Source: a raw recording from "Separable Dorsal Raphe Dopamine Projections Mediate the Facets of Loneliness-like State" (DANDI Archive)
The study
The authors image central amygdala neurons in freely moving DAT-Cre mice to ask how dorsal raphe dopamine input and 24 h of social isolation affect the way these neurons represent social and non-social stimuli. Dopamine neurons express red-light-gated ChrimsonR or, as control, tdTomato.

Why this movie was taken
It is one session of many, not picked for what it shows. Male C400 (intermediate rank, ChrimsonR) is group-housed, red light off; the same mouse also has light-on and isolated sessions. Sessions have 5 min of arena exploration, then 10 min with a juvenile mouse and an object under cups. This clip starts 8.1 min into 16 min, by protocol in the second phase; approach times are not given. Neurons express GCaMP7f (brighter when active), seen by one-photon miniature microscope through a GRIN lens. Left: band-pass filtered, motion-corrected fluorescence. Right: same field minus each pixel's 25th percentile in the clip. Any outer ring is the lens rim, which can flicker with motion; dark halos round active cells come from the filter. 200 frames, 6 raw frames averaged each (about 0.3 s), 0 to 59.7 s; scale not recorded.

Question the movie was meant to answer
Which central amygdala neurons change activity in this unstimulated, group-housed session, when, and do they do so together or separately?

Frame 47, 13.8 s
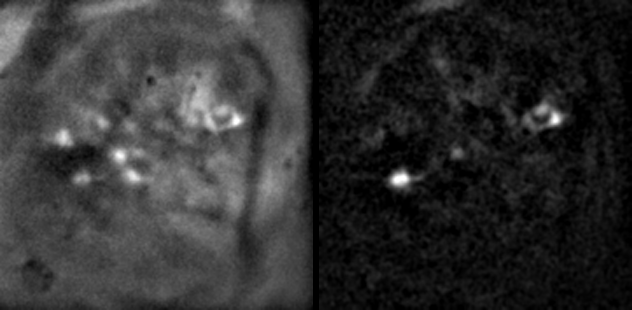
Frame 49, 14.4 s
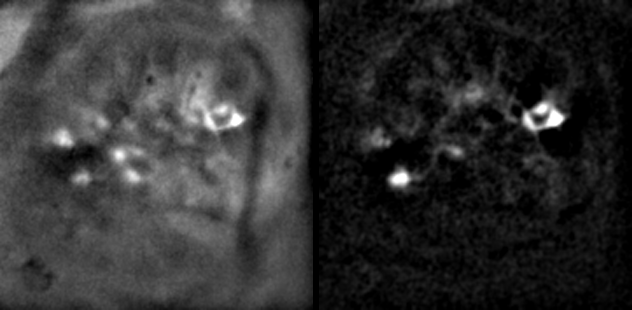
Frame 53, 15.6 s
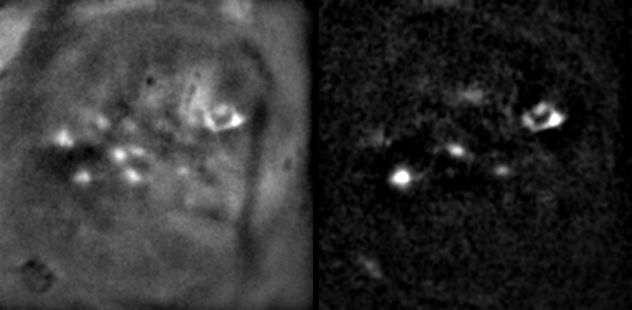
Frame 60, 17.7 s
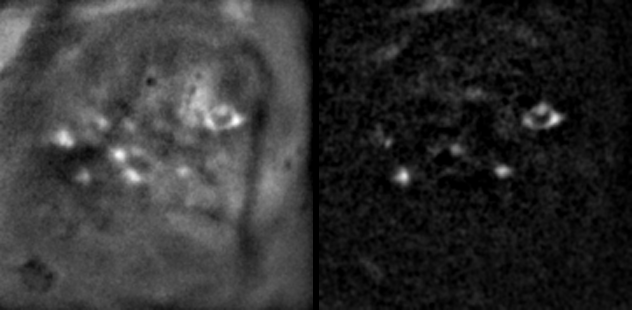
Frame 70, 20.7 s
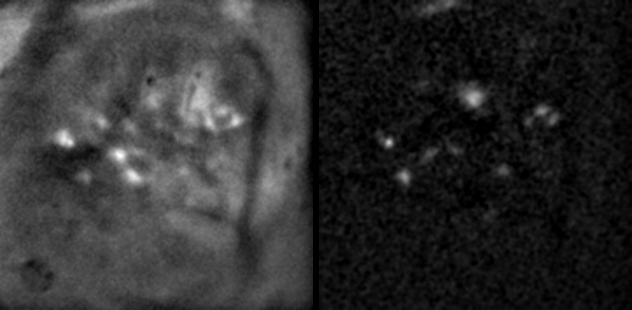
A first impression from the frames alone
Touching parts of one ring-shaped cluster fire in changing combinations. All lobes rise together at 13.8-14.4 s. The upper lobe fires almost alone at 22.2 s, then dims while the inner lobe and outer corner fire at 25.2 s. The outer corner fires with no visible inner-lobe burst at 41.1 and 58.5 s. One soma with an indicator-free nucleus should brighten around its whole rim, so several packed neurons with only partly shared input are likely. The alternative is one cell whose thick dendrites load calcium semi-independently. Either way, immediate neighbours here are not a fixed unit. The ring's centre stays dark, so it could hold a non-expressing cell or a vessel cross-section (guess). Filter halos may hide weak co-activity.

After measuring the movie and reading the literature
Adjacent amygdala neurons fire together or alone
What looks like one glowing ring in a mouse's central amygdala is most likely two or three adjacent nerve cells: in one minute they had five bursts, of which three involved only one part of the ring.

Two tests that would settle this, two-photon imaging and source extraction on unfiltered full-session data, could not be run. What follows is from one ring in one mouse.

The ring at the edge of the diffuse patch is most likely a knot of neurons rather than one cell. In a minute it has five events. One, at 14 s, lights all three lobes. One, at 25 s, lights the left and outer lobes. Three light one lobe only: the upper at 22 s, the outer at 41 and 58.5 s. In those three the active lobe rises by 26-31 units and the others change by -0.5 to -3.5, the size of the filter halo measured at the same distance in other directions. Within single spots the two halves correlate at 0.90-0.97; between lobes at 0.44-0.71.

Upper and outer thus behave as separate cells (about 95%). The left lobe is less sure (about 85%): it never fires alone, but stays silent in two of outer's four events and has its own processes and time course. The bottom of the ring is mainly a tail of the outer unit.

Some measurements go against a stronger story. Left precedes outer at 25 s but follows it at 14 s, so there is no fixed order. Rank analysis does not separate the ring from same-size windows round other spots. The upper lobe falls by 10-11 units while its neighbours fire at 25 s, more than the halo measured elsewhere; decay, halo or inhibition cannot be told apart. The 14 s event falls within about two seconds of onsets in four other spots, so it need not reflect local input.

In the isolated session the upper part is bright alone at the start and the outer part then fires alone (1 of 1 onset). In the light-on session 3 of 4 events involve one part only, but lobe identity is uncertain. Matching across days is by form and position. No other mouse opened shows the ring.

Could the processing create it? Motion is at most 0.45 pixel. Averaging six raw frames blurs order below 0.3 s but cannot silence a lobe through a decay lasting seconds. The one-minute excerpt limits counts. One-photon projection could make cells at different depths look adjacent, so contact is not shown.

The source paper extracts single neurons; the passages read contain no neighbour analysis. The nearest known work demixes adjacent neurons with separate traces; amygdala and striatal studies find partial local synchrony or intermingling. The observation is true, its first interpretation only partly established, and the finding ordinary: a caution against drawing one region round the ring.

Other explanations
1. One large neuron with semi-independent dendrites (about 5% for the whole ring). For: tails join the lobes in the image; left always fires with outer. Against: upper and outer are each as wide as other active spots and fire at full amplitude alone, in two sessions for outer.
2. Left is a thick process of the outer neuron, so only two cells (about 10%). For: left fires in 0 of 2 events without outer. Against: no left rise above halo in outer's 2 solo events; left peaks and decays on its own course; left rises first at 25 s.
3. One soma with a dark nucleus (under 2%). Against: three of five events light one lobe only; halves of single spots correlate at 0.90-0.97.
4. Motion or focus (under 1%). Against: shift at most 0.45 px; fast-rise slow-decay transients.
5. Filter halo faking solo firing (under 2%). Against: measured halo is mostly 1-4 units.
6. Cells at different depths that only look adjacent (about 40%; compatible with the best reading). One-photon projection cannot exclude it.
The dark centre may be a gap, a non-expressing cell or a vessel: cannot tell.

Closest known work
Nearest: PMC5871355 (CNMF-E; opened, passages). Same: nearby and overlapping neurons in one-photon endoscope movies keep separate traces and can be demixed, in striatum, prefrontal cortex, hippocampus and BNST. Different: not CeA. What is left as new is one CeA example in one mouse.

Also opened by passages:
- PMC12316461 (source): same data, single CeA neurons with diverse responses; no neighbour analysis found.
- PMC13735391: BLA through GRIN lens, synchrony falls with distance (R = -0.31, -0.28). Same question; BLA during slow-oscillation states, with no CeA.
- PMC12614800: BLA interneurons of different response type are spatially intermingled, not clustered. Same idea; BLA.
- PMC12844889: striatal direct-pathway neurons more co-active when near. Same kind of partial local synchrony; striatum.
Search result only, not opened: PMC8202083, CeLC calcium imaging with an implanted CMOS device.

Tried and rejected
- Left leading outer as a rule: true in 1 of 2 events, reversed in the other. Withdrawn.
- Singular values as proof of several cells: same-size control windows round spots B and E give similar ratios. Withdrawn; the silent control patch in a check was too easy.
- Three-component NMF on the main movie merged left with outer and spent the third component on background. Onset-difference templates were used instead; the left template is noisy (peak 11.8) and fits have R2 0.71-0.95.
- Mutual inhibition at 25 s: not separable from decay plus halo.
- Local synchrony from shuffles: post hoc, too few events.
- C395: components mix several cells, loose support only.
- Light-on session lobe identities: not matched with confidence; two parts rise together at frame 33.

